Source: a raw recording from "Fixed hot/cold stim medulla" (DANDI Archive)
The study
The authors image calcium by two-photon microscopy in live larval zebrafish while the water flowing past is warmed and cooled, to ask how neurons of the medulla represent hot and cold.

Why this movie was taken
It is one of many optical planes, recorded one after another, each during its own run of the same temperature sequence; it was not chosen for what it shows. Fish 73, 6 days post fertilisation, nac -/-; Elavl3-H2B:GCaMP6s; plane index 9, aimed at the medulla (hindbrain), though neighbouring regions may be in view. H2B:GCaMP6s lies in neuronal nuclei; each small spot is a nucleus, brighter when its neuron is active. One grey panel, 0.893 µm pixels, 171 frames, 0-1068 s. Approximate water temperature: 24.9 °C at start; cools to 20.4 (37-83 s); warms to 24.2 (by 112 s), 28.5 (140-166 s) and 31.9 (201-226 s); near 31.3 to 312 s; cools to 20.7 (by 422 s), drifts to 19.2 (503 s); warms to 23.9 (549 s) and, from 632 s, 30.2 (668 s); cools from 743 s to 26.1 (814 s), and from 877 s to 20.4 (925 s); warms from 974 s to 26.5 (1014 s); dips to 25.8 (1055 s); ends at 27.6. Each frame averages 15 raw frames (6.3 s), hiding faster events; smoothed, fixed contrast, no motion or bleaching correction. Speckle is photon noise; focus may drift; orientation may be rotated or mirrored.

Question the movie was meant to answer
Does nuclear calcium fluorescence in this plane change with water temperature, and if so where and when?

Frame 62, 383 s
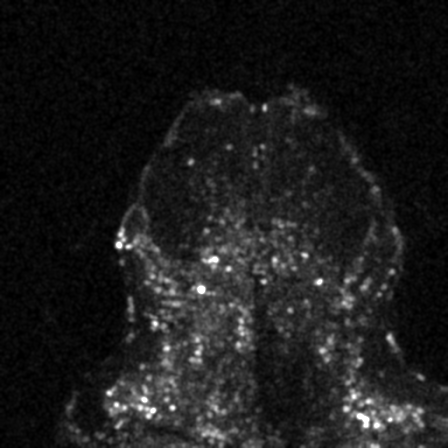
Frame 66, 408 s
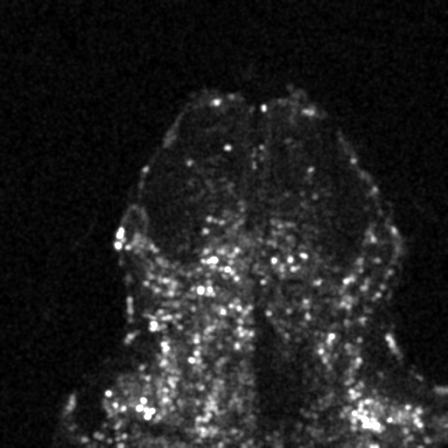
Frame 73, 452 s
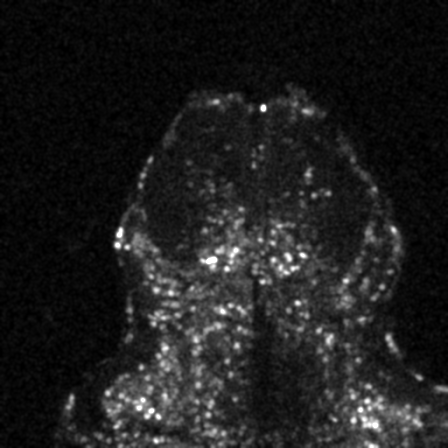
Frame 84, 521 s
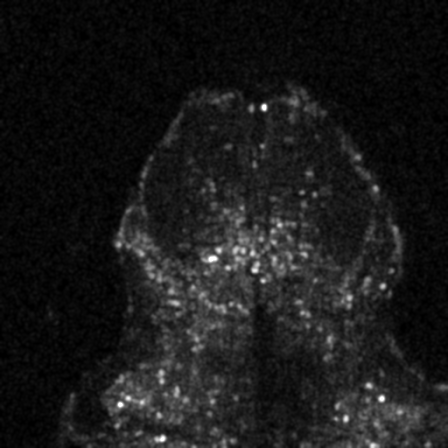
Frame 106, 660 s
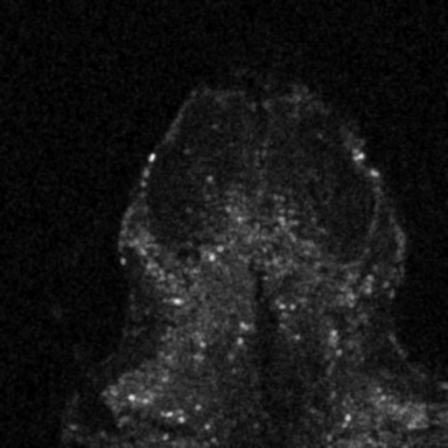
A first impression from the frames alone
A roughly mirror-image pair of neurons leads every cooling, at different absolute temperatures. The frames show these two nuclei standing out at 352-364 s and again at 772-798 s while most neighbours are dim, in water near 28-29 °C. The one on the side of the persistent bright midline pair also leads at 57 s, near 23 °C. It fades within about 20 s of the end of both fast coolings to deep cold (427-440 and 930-936 s), and the partner dims earlier (from 396 s). Onset from different starting temperatures and loss in steady cold fit a cooling-rate signal. The near mirror symmetry is inference from position, but it suggests one bilateral cell type that could be found again in other fish. A depth shift accompanies one onset (339-352 s).

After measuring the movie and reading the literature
A left-right neuron pair active during cooling
In two of three fish larvae, one nerve cell on each side of the hindbrain brightened during long coolings, flickered in step with its opposite partner, and went quiet once the water stayed cold.

A fish that is being cooled needs to notice before the water is dangerously cold. In this larva two hindbrain nuclei behave as though they carry such news, but the evidence is narrower than it first looked.

What failed comes first. A common search for mirror pairs succeeded in 1 of 5 other movies. Held-out fits do not show that adaptation explains the cells better than the rate of cooling, and a proposed cut-off near 20 °C helped rate in only 3 of 4 cells. The pair does not lead every cooling: 14 of 84 nuclei precede its left member in the first, and by average delay in the two coolings from warm water it ranks second and third of 99. Its nuclei are not clearly large. It also has brief events outside cooling.

What stands: the nuclei lie about 53 µm either side of the midline. They are dark in warm water, brighten in all three long cooling periods, and fall silent in lasting cold, when 84 of 113 cooling-raised nuclei keep over half their rise. Onset falls near 23 °C in one cooling and near 28 °C in two, and absolute temperature predicts almost nothing (held-out R² at most 0.10). So falling temperature, not a fixed temperature, is the better description.

The two also flicker together. Among 346 other nuclei, each one's best whole-trace match is its partner. The flicker survives removal of image changes expected from focus or movement. Such correlation is high but not unique among active cells.

In fish 91 the nucleus most like the fish 73 pair and its mirror-side partner are reciprocal best matches among 570, 7 px from exact symmetry. The slow course is shared between fish; the fast flicker is not. Its first-cooling response is weak, and the pair lies closer to the midline. One nucleus in plane 7 of fish 73 looks similar but lacks a mirror partner. Thus 2 of 3 fish, and 2 of 6 movies, show a pair.

The cause is untested. Rate, departure from a recent level, and a motor or arousal drive all remain open, as swimming and flow were not available. The averaging of 6.3 s hides which side leads, but blur cannot couple nuclei 106 µm apart.

Nearest opened paper is PMC12151342, where larval swimming depends on the derivative of temperature. Cooling responses are not new in themselves; a matched single-nucleus pair was not found in print, though no source paper could be read. The deciding test is several registered fish, with swimming recorded and cooling rate and starting temperature varied independently.

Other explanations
1. Pure cooling-rate signal, no cold limit (about 20%). For: held-out R² 0.44-0.60, as good as or better than recent level in 3 of 4 cells. Against: same slow rate, different response at 25 and 20 °C; silence at 1029-1055 s.
2. Absolute-temperature threshold or band (under 3%). Against: held-out R² 0.10 or less in 4 of 4 cells.
3. Focus drift, motion or an optical effect (about 4%). For: the image structure changes with temperature; frames 66 and 73 correlate 0.90 against 0.96 for neighbours. Against: the shared flicker stays 0.74 in fish 73 (from 0.76) and 0.74 in fish 91 (from 0.72) after removing 8 image components and local background; circular-shift maximum 0.41 in each.
4. Motor or arousal state, or water flow, rather than temperature (about 25%, may overlap with the best explanation). For: flicker has no counterpart in the ramp and differs between fish (fast r 0.05-0.20); events occur outside cooling. Against: weak relation to global brightness (0.17-0.24) and image motion (0.07, L). At the 132 s brain-wide event L rises slightly (about a fifth of its maximum after background removal) and R does not.
5. Chance mirror pairing (about 5%). For: partners near the mirror point occur for 16 of 183 active nuclei in fish 73 (3.3 expected) and 10 of 266 in fish 91 (2.7 expected), so symmetry is not special. Against: about 0.5% of nuclei lie near each mirror point, and the top match fell there in both fish.

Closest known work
Nearest opened: PMC12151342 (passages only). Same: larval zebrafish, temperature change matters (swim generation depends on the temperature derivative; mixed-selectivity neurons in its abstract). Differs: passages read concern swimming; 'cold' and 'cooling' matched only in references and no bilateral pair was met.
PMC10611468 (passages only): review of mammalian thermosensory thalamus. Same: single central neurons answer cooling, some step-like, some graded. Differs: species and region; no bilateral pair met.
PMC8996001 (not opened, abstract seen): hypothermia as anaesthetic in larvae; background only.
From memory, not tested: Haesemeyer and colleagues' heat-circuit work (2018, 2019) describes hindbrain ON and OFF cells; the two ids tried were not in the open collection.
Left as new: not cooling responses themselves, but a left-right pair of single nuclei with matched slow and fast activity, in 2 of 3 fish.

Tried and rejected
Rejected: absolute-temperature models; focus and movement as the main cause; unusual size; 'leads every cooling'; fast flicker locked to the stimulus across fish; a mirror partner in plane 7 (candidate (197,283) ranks 11th of the nuclei). Withdrawn after held-out testing: adaptation as better than rate, and a well-supported cold cut-off.
Averaging and excerpting: each frame averages 15 raw frames (6.3 s), with 1.3 px smoothing (0.8 in fish 91), fixed contrast and gamma. This hides faster order, so which side leads cannot be told, and saturation flattens L. Blur cannot link nuclei 106 µm apart; a whole-frame fluctuation could, but the flicker survived its removal. Single planes can miss a partner at another depth.
Other measurements against: in fish 91 the pair is early but not first (about 3-6% of scored nuclei precede it), and neither nucleus passed the first-cooling criterion; its fast correlation, 0.72, is below that movie's 95th percentile of all active pairs (0.82), though best for that cell; the main pair's 0.75 is near the 99th percentile (0.74) of all active pairs and its full-trace 0.90 near the 99th (0.89), so such values are not unique. Fish 91 and fish 73 pairs lie at different lateral distances (about 41 and 53 µm).

